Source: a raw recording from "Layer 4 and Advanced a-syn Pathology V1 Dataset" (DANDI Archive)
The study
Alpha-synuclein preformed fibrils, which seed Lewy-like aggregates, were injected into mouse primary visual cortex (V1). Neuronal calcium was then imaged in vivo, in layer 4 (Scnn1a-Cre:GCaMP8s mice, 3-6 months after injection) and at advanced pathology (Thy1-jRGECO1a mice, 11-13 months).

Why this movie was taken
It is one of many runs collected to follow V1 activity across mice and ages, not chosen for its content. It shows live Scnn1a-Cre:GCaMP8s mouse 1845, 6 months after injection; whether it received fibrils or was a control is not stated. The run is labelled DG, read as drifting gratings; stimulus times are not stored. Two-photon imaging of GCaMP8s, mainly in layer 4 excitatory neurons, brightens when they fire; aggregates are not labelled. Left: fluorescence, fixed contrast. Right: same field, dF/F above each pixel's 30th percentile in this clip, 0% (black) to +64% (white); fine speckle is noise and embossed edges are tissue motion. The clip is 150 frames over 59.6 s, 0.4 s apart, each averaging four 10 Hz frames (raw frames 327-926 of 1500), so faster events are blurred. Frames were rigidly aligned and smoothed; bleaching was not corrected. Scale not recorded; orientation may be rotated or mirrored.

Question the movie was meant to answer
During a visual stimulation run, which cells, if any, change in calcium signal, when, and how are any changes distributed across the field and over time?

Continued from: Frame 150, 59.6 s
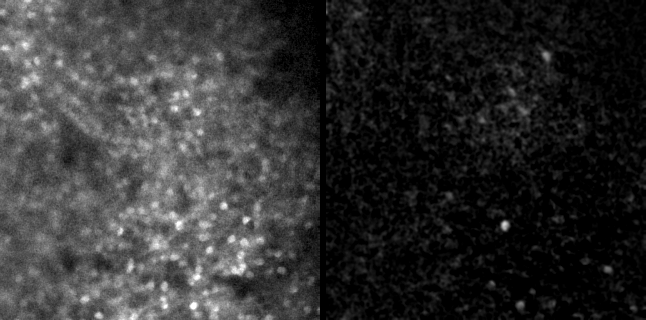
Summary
Excitatory layer 4 neurons of V1 receive thalamic visual input and share it through recurrent connections, while inhibition limits how many fire. GCaMP8s reports the calcium that enters with their spikes. In this clip most neurons stayed near baseline, and small groups fired in turn. Most of the first group faded by 3.2 s; a largely different one rose from 4.4 s and peaked together at 7.2 s. One neuron, moderately raised before, was strongly active from about 10 to 17 s, probably through repeated spiking, and a different group joined it around 14 s. After a lull near 20 s, lower-cluster neurons fired in bouts from 24.8 s to about 35 s. Near silence at 37.6 s gave way to broad recruitment at 38.8-39.2 s, which reused much of the 7.2 s group, faded by about 40 s and partly returned at 41.2 s. Two lower-cluster neighbours then dominated until 44 s. Later activity passed between distant cells and a touching pair (49.6-51.2 s), nearly stopped at 55.2 s except in one upper-left neuron, and ended with one lower-cluster burst at 59.6 s. Diffuse signal rose and fell by up to about 15%, usually almost equally over bright tissue and vessel shadow, so brightness or focus changes probably contribute alongside neuropil. It makes groups look larger or smaller than they are.

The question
The movie answers this partly. It shows clearly that scattered individual neurons change, usually in bouts of under a second to several seconds, many of them in the lower cluster but also at upper left and on the right. Bouts are mostly staggered, with a few moments when a dozen or more cells are raised together (7.2, 14.4, 38.8-39.2, 41.2 and 50.8-51.2 s). The frames at 14.8 s (group persisting as the haze collapses), 39.2 s (ensemble still active without haze), 42.4 s (two dominant neighbours) and 59.6 s (single burst) show this best; 37.6 s shows a lull. The movie cannot show whether any response was visually evoked, because stimulus times are missing, and with treatment unknown it says nothing about fibril effects.

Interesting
1. One neuron stayed strongly raised for about 7 s (10-17 s), with a dip near 12.5 s. It could be strongly driven by a preferred stimulus, or unusually excitable. I am fairly sure the signal is real, but unsure of its cause. Aligning it to stimulus times, repeating trials and making targeted electrical recordings would test this.

2. Much of one ensemble was recruited twice. Of the 18 sites clearly raised at 38.8-39.2 s, 12 were also raised at 6.8-7.2 s, against about 1.4 expected if each cell's activity were shifted at random in time, and 9 were raised at 41.2 s. A repeated grating orientation or a recurring spontaneous ensemble could do this. Confidence is moderate: moments of equal field brightness at 10.0 and 30.4 s did not bring these cells back, but the surrounding tissue also looked slightly alike at the two times, so a shared focal position is not excluded. Stimulus times, repeat trials, grey-screen runs and full-rate motion traces would separate these.

3. Two touching neurons were raised together at 49.6 s, gaining signal as the diffuse signal fell, and were seen again as two somata at 51.2 s. Shared input, local coupling or similar tuning could link them. I am confident that they were co-active at 49.6 s, but not that they are linked, since one episode could be chance or optical overlap. Correlations across trials with neuropil subtraction, tuning curves and paired recordings would test it.

